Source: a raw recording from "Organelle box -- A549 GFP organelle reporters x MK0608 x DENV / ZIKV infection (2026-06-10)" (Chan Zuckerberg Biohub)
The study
Live human lung adenocarcinoma cells (A549) carrying a GFP organelle marker and an mCherry virus reporter are filmed with or without dengue or Zika virus, and with MK-0608 (blocks viral genome replication) or its solvent DMSO.

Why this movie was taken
It is one field of well C1, dengue virus plus DMSO, one of 16 fields filmed there. Companion movies show infected cells with MK-0608 (30 µM) and uninfected cells with either treatment. Top left: GFP-SEC61B, endoplasmic reticulum. Top right: label-free phase, one plane. Bottom left: mCherry reporter pAL40, a dengue infection sensor; from general knowledge, not the record, such sensors are anchored in the endoplasmic reticulum and move into the nucleus when cut by the viral protease. Bottom right: merge, GFP green, mCherry magenta. Spinning-disk confocal; GFP is a maximum projection that may not span the whole cell depth. Four frames at 0, 6, 12, 18 h after the first, which was taken a few hours after virus was added (dose not given). 0.352 µm per pixel; fixed contrast, gamma 0.7; the brightest parts can saturate. No bleaching, drift or focus correction. Cells can move, divide or detach unseen between frames.

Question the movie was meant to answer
Do the sensor signal, the endoplasmic reticulum marker and the cells change over 18 h in this well, and if so how and when?

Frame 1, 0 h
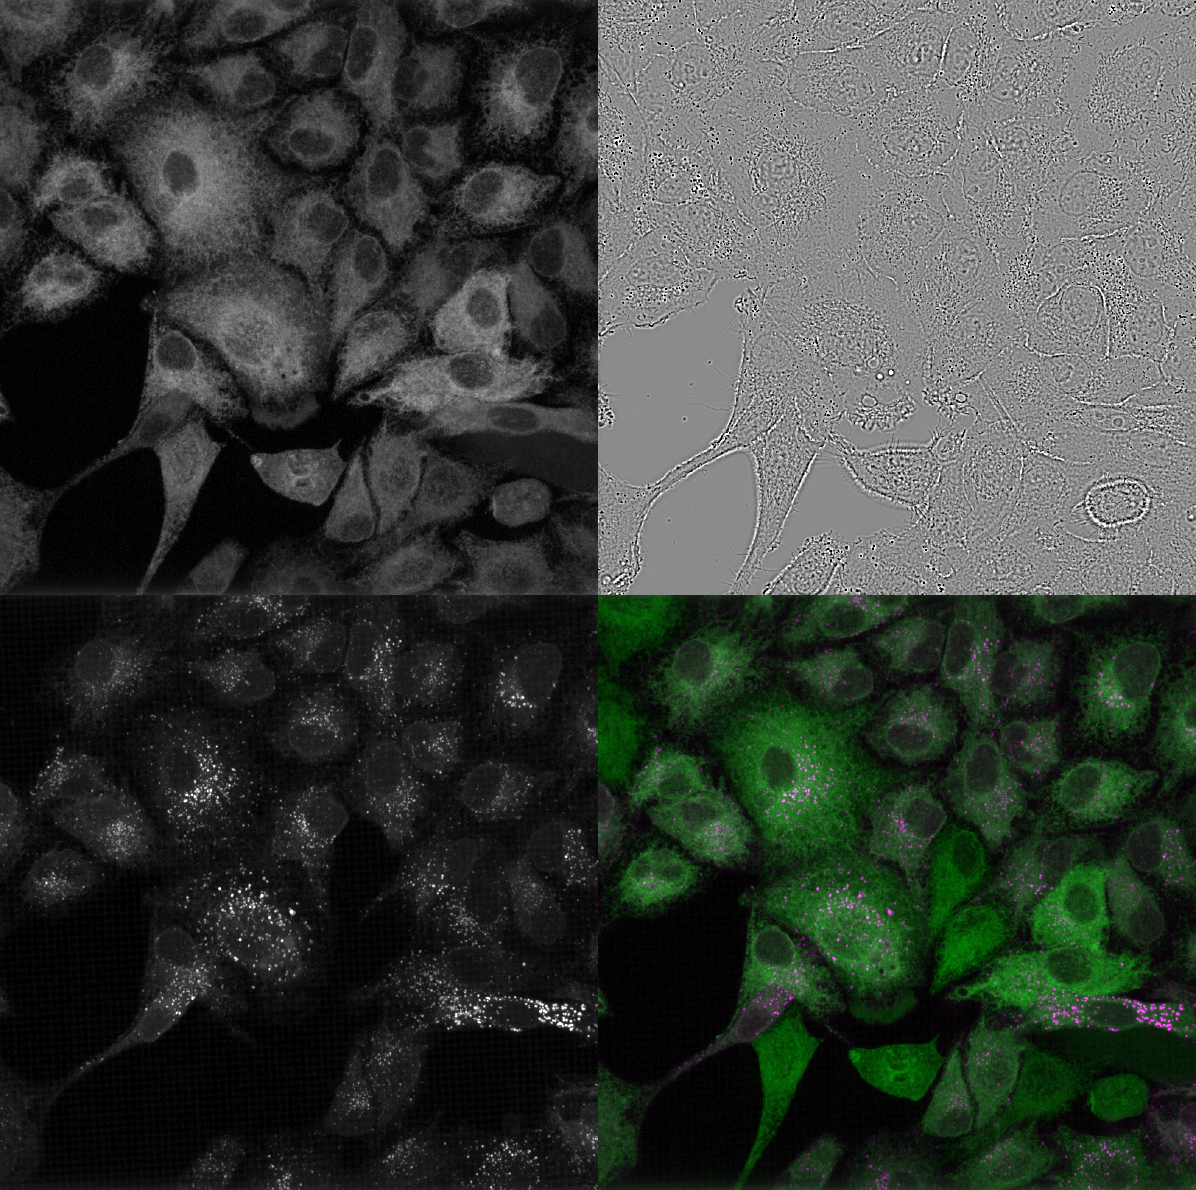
These A549 cells are an epithelial line whose endoplasmic reticulum (ER) is both the protein-secretion factory and the site where dengue is known to work. Incoming viral RNA is translated there into a polyprotein, the viral protease NS2B-NS3 helps cut it apart, and the genome is copied in pockets of remodelled ER membrane. GFP-SEC61B, a translocon subunit, reports the shape of the ER. The sensor should stay on the ER until the protease frees its mCherry to enter the nucleus. With only DMSO present, nothing blocks replication, so any cell that took up virus can progress.

So far the cells show no clear sign of protease activity. Nuclei are dark for mCherry, with faint sensor in the cytoplasm and around some nuclear envelopes, as expected for uncut, ER-anchored reporter. Its bright perinuclear puncta are probably lysosomes or aggregates holding degradation-resistant mCherry, rather than viral factories. Several cells carry GFP but almost no sensor, so they cannot report infection. The ER forms a nuclear envelope and a mesh thinning toward the edges, without obvious collapse. Most cells are flat and spread beside an open gap; one rounded, sensor-poor cell could be dividing or stressed. Infection may already be under way, but below what this sensor detects.

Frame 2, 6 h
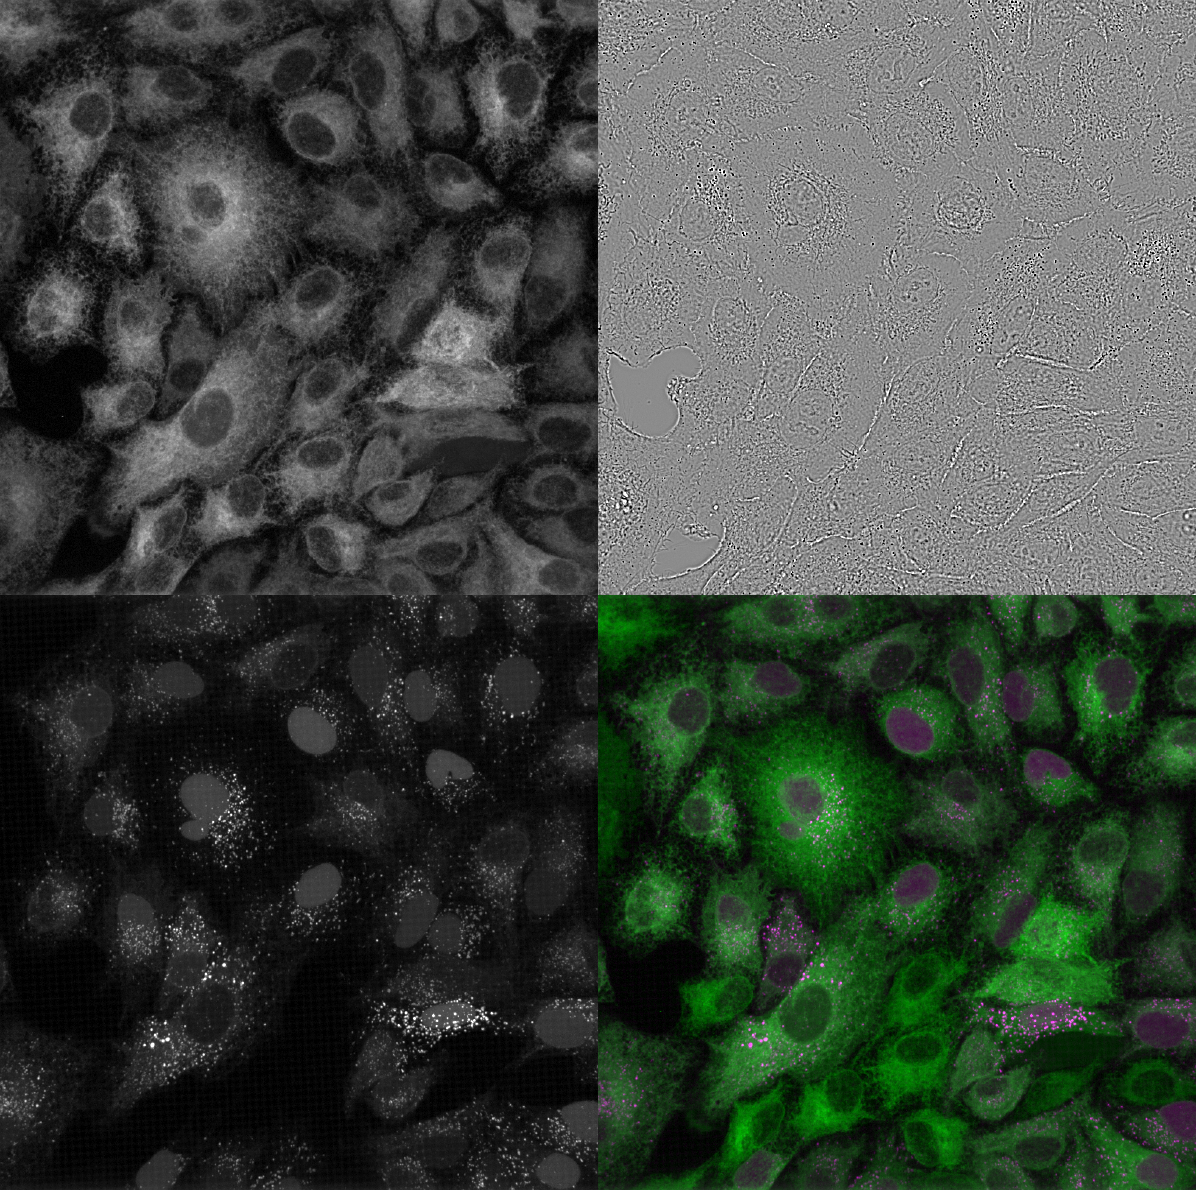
Viral protease is now active in many of these cells: mCherry fills roughly a dozen or more nuclei that were dark at 0 h. This is what cutting the ER-anchored sensor should do, freeing mCherry for nuclear import. Incoming RNA has therefore probably been translated into working NS2B-NS3, with genome copying likely supplying more template. In the large, spread cell, mCherry fills both the main nucleus and a small nuclear body beside it, so both probably import protein.

The response is uneven. Some sensor-bearing nuclei stay dim or dark, which could reflect later entry, less virus or less reporter; sensor-poor cells remain unreadable. Perinuclear puncta persist in converted cells, supporting a lysosomal or aggregated pool that the protease does not release.

The ER has not collapsed: SEC61B still outlines envelopes and a fine mesh in nuclear-positive cells. Cells have spread or moved into most of the open gap, so protease activity precedes any obvious damage here.

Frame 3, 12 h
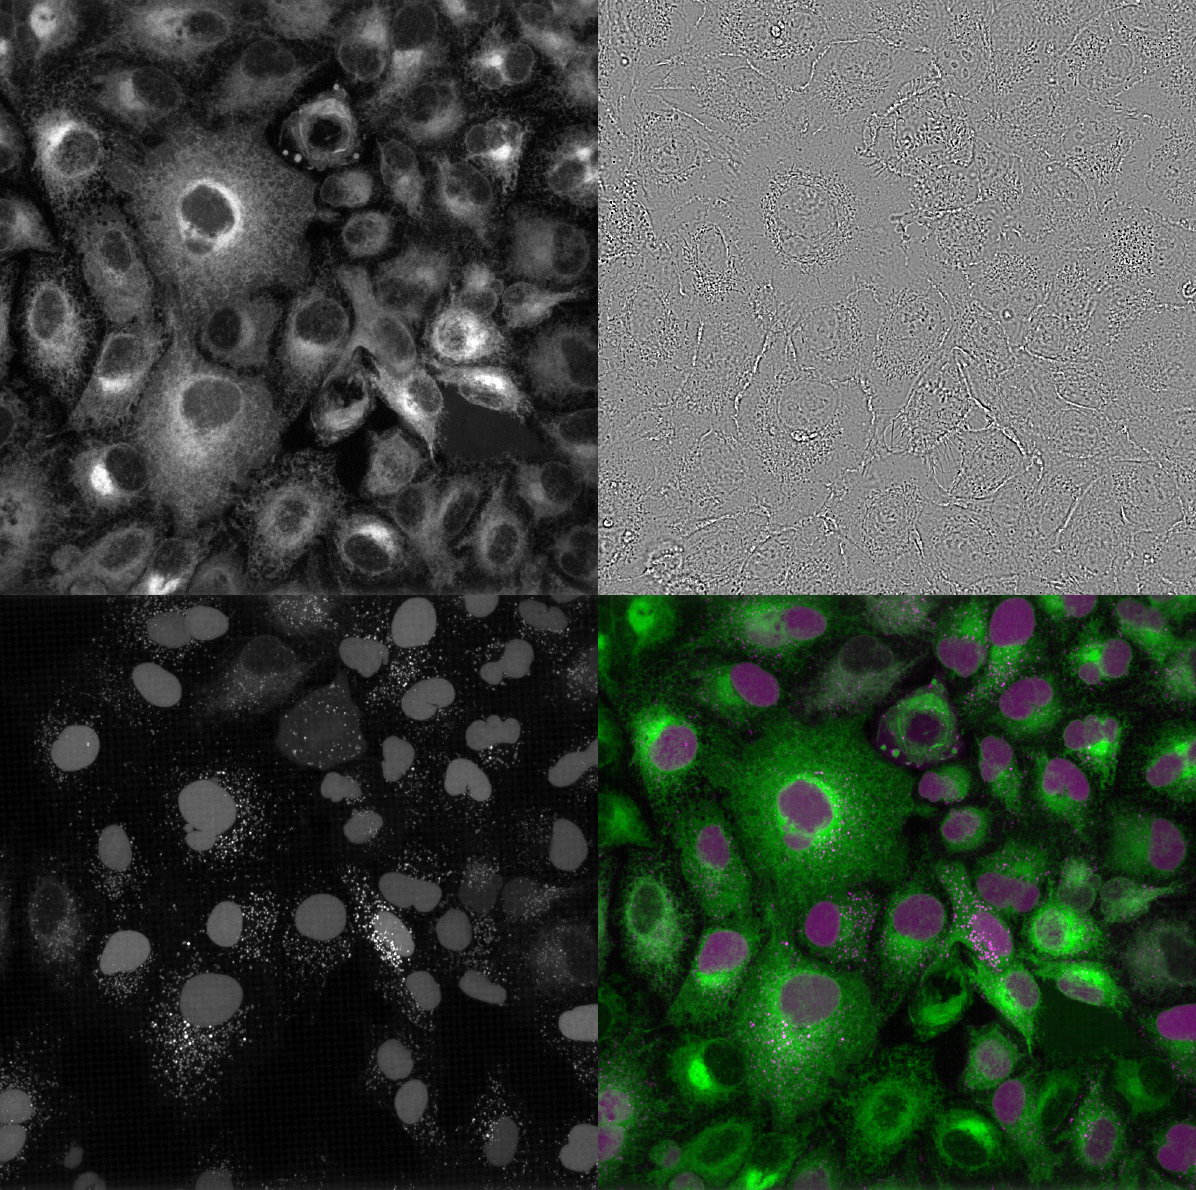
Dengue protease activity has become widespread, and the ER is now being reorganised. Most sensor-bearing cells have mCherry-filled nuclei and little diffuse cytoplasmic sensor left, so cutting has probably outpaced supply of new reporter. A few still keep ER-like sensor around dark nuclei.

SEC61B, an even mesh at 6 h, is now concentrated in bright crescents or patches beside many nuclei, some of them indented and a few already lobed; the large spread cell has a bright perinuclear collar. The peripheral mesh persists, so ER is being gathered rather than lost. Elsewhere, Zika and dengue viruses gather ER into perinuclear replication compartments, shown for Zika to hold viral proteins and double-stranded RNA (PMC10754076), but stress or cell thickening could contribute. Some sensor-poor cells have these patches too, suggesting infection the sensor cannot report, while unconverted cells largely keep a spread mesh.

One cell has mCherry throughout, filling even the dark centre that its ER curves around without a clear nuclear envelope; mitosis mixing freed reporter is likely, although dying is possible. A second, sensor-poor cell also has ER wrapped around an irregular dark centre. Both have drawn in from their neighbours, leaving only narrow gaps. The old open gap is closed, and the layer shows no widespread loss.

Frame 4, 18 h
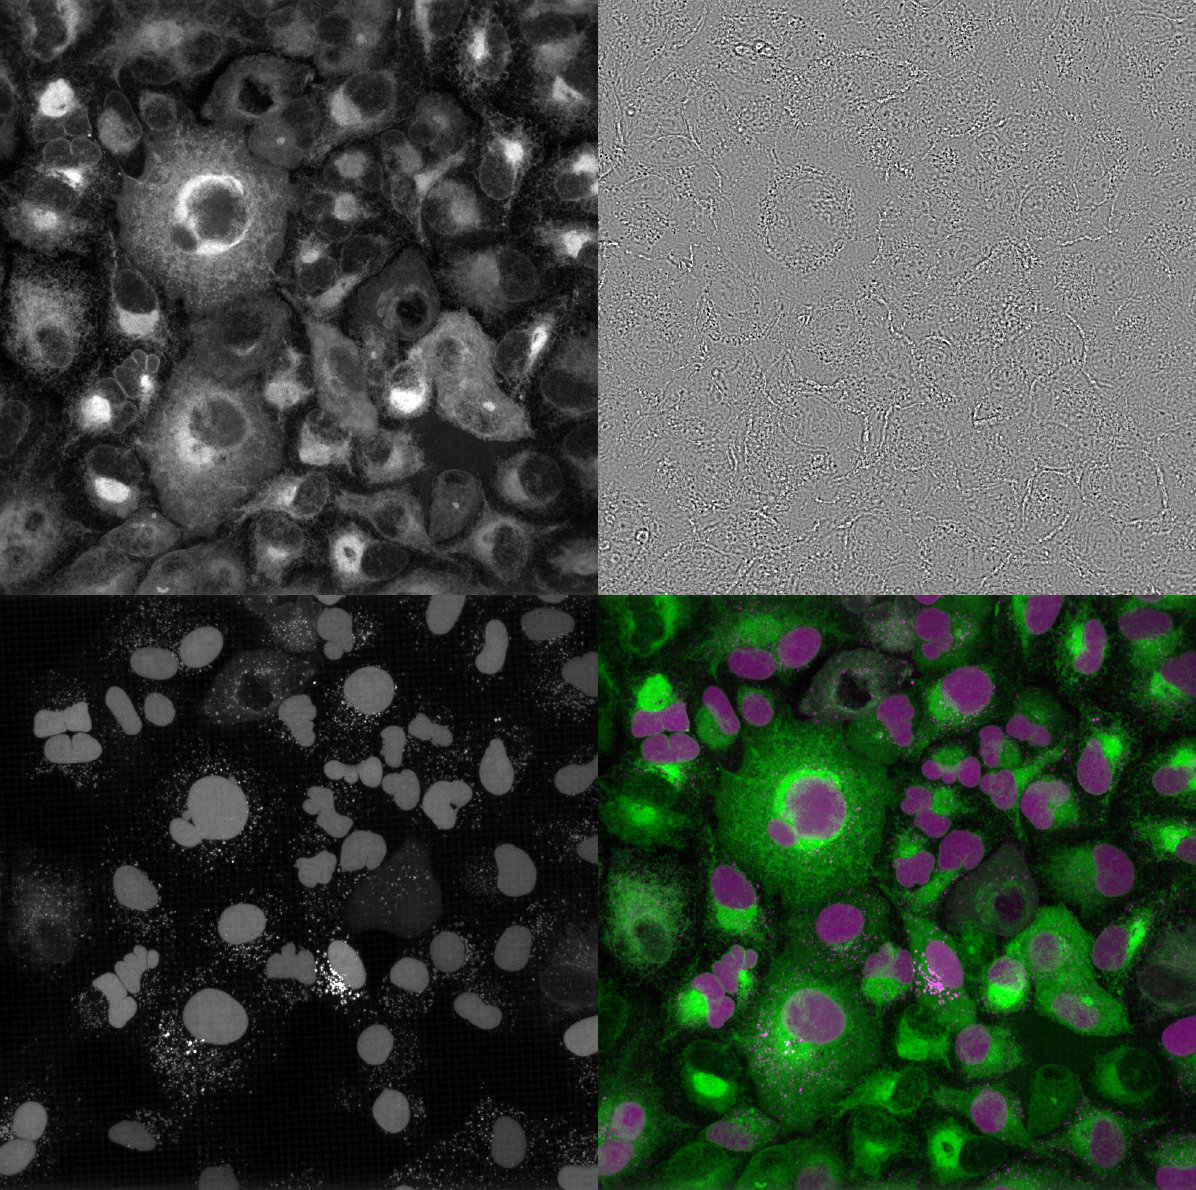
Protease conversion has reached most readable cells while ER remodelling advances. Few further nuclei have filled since 12 h, but those already filled have brightened by about a quarter, so reporter is still being made, cut and imported. In many converted cells the SEC61B crescents of 12 h have become compact juxtanuclear masses, with a dimmer peripheral mesh, so ER continues to be drawn inward. At least two interphase cells still have ER-anchored sensor, a dark nucleus and no ER mass, which links compaction to infection within this layer. Sensor-poor cells also form such masses.

Nuclei have also changed. More of them are deeply lobed or clustered, and in two places where one smooth nucleus lay at 12 h, paired lobed groups now sit with ER masses beside them. Division with faulty nuclear reassembly probably occurred between frames, although ER pressing on nuclei could contribute. Two cells look mitotic, with ER around a dark centre, but differ in sensor state. In one, faint mCherry fills cytoplasm and centre alike, as freed reporter would after envelope breakdown. In the other, sensor stays with the ER and is excluded from the centre; it lies where an unconverted cell sat at 12 h, so it probably entered division with its sensor still uncut.

The layer remains largely intact, so infected cells tolerate this remodelling without widespread detachment by 18 h.

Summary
Dengue translates its genome on the ER and copies it in remodelled ER membrane. Its protease, NS2B-NS3, should also cut the ER-anchored sensor, freeing mCherry to enter nuclei. At 0 h sensor-bearing cells kept dark nuclei, faint cytoplasmic sensor and bright, probably lysosomal, puncta, with SEC61B in a spread mesh. By 6 h a dozen or more nuclei had filled with mCherry to varying degrees, while the ER still looked normal and cells were closing the open gap. By 12 h most readable cells had converted, and SEC61B was gathering into juxtanuclear crescents and collars. By 18 h few more cells had converted but filled nuclei were brighter, crescents had become compact masses in many cells, and more nuclei were lobed or clustered. The layer remained largely intact. The order suggests that viral protein production comes first and large-scale ER reorganisation follows, probably as replication membranes and viral proteins accumulate, although stress could contribute. A similar order was reported in other dengue-infected cells, where an ER-anchored reporter began moving into nuclei about 8 h after infection and its signal rose with perinuclear ER signal (PMC9640912).

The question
All three changed. The sensor went from nuclear-dark (0 h) to nuclear in a subset (6 h) and in most readable cells (12 and 18 h), brightening to the end; at least two interphase cells never converted. The ER marker changed later, between 6 and 12 h, and compacted further by 18 h. Cells first spread into the gap, as they also did in uninfected wells; lobed nuclei appeared by 12 h and increased by 18 h, without widespread loss. Six-hour gaps hide onsets and many cell identities. This movie alone cannot assign cause, but companion fields help. One uninfected field per treatment showed neither mCherry-filled nuclei nor progressive ER compaction, so both changes go with virus. In two dengue plus MK-0608 fields no filled nuclei were evident at 6 h, a minority were filled at 12 h and about 30 per field were by 18 h, while compact ER masses remained rare. The drug therefore delayed rather than abolished protease activity, possibly because incoming genomes are still translated or the block is incomplete; strong ER compaction probably needs replication or a longer time after conversion. These are few fields from single wells, and sensor-poor cells remain unreadable.

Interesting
1. Lobed nuclei appeared in paired groups where single smooth nuclei lay at 12 h. Infected cells may enter division but segregate chromosomes or rebuild nuclei poorly. Flat, mitotic-looking cells also occur in uninfected wells, and some lobed nuclei occur with MK-0608, so neither is specific to strong ER remodelling. Moderate confidence in the lobing, low in its cause. Test: film a histone marker every few minutes, with uninfected controls and cell-cycle arrest.

2. ER masses sit in nuclear concavities, including in sensor-poor cells; one at 18 h has a hollow core. They may be perinuclear replication compartments that deform the nucleus. Over short treatments, Zika compartments moved inward without needing microtubules or actin (PMC10754076), so gathering at the centrosome is not the only explanation. Confident of the association, unsure of the mechanism. Test: stain double-stranded RNA, NS3, Golgi and pericentrin; depolymerise microtubules for longer; use electron microscopy.

3. At least two interphase cells among converted neighbours kept their sensor on the ER and nuclei dark from 12 to 18 h, and a third unconverted cell apparently entered division. They may have escaped infection or be restricting it, for example through interferon. Moderate confidence that they stayed unconverted, low in why. Test: viral RNA staining in the same cells, and JAK inhibition.

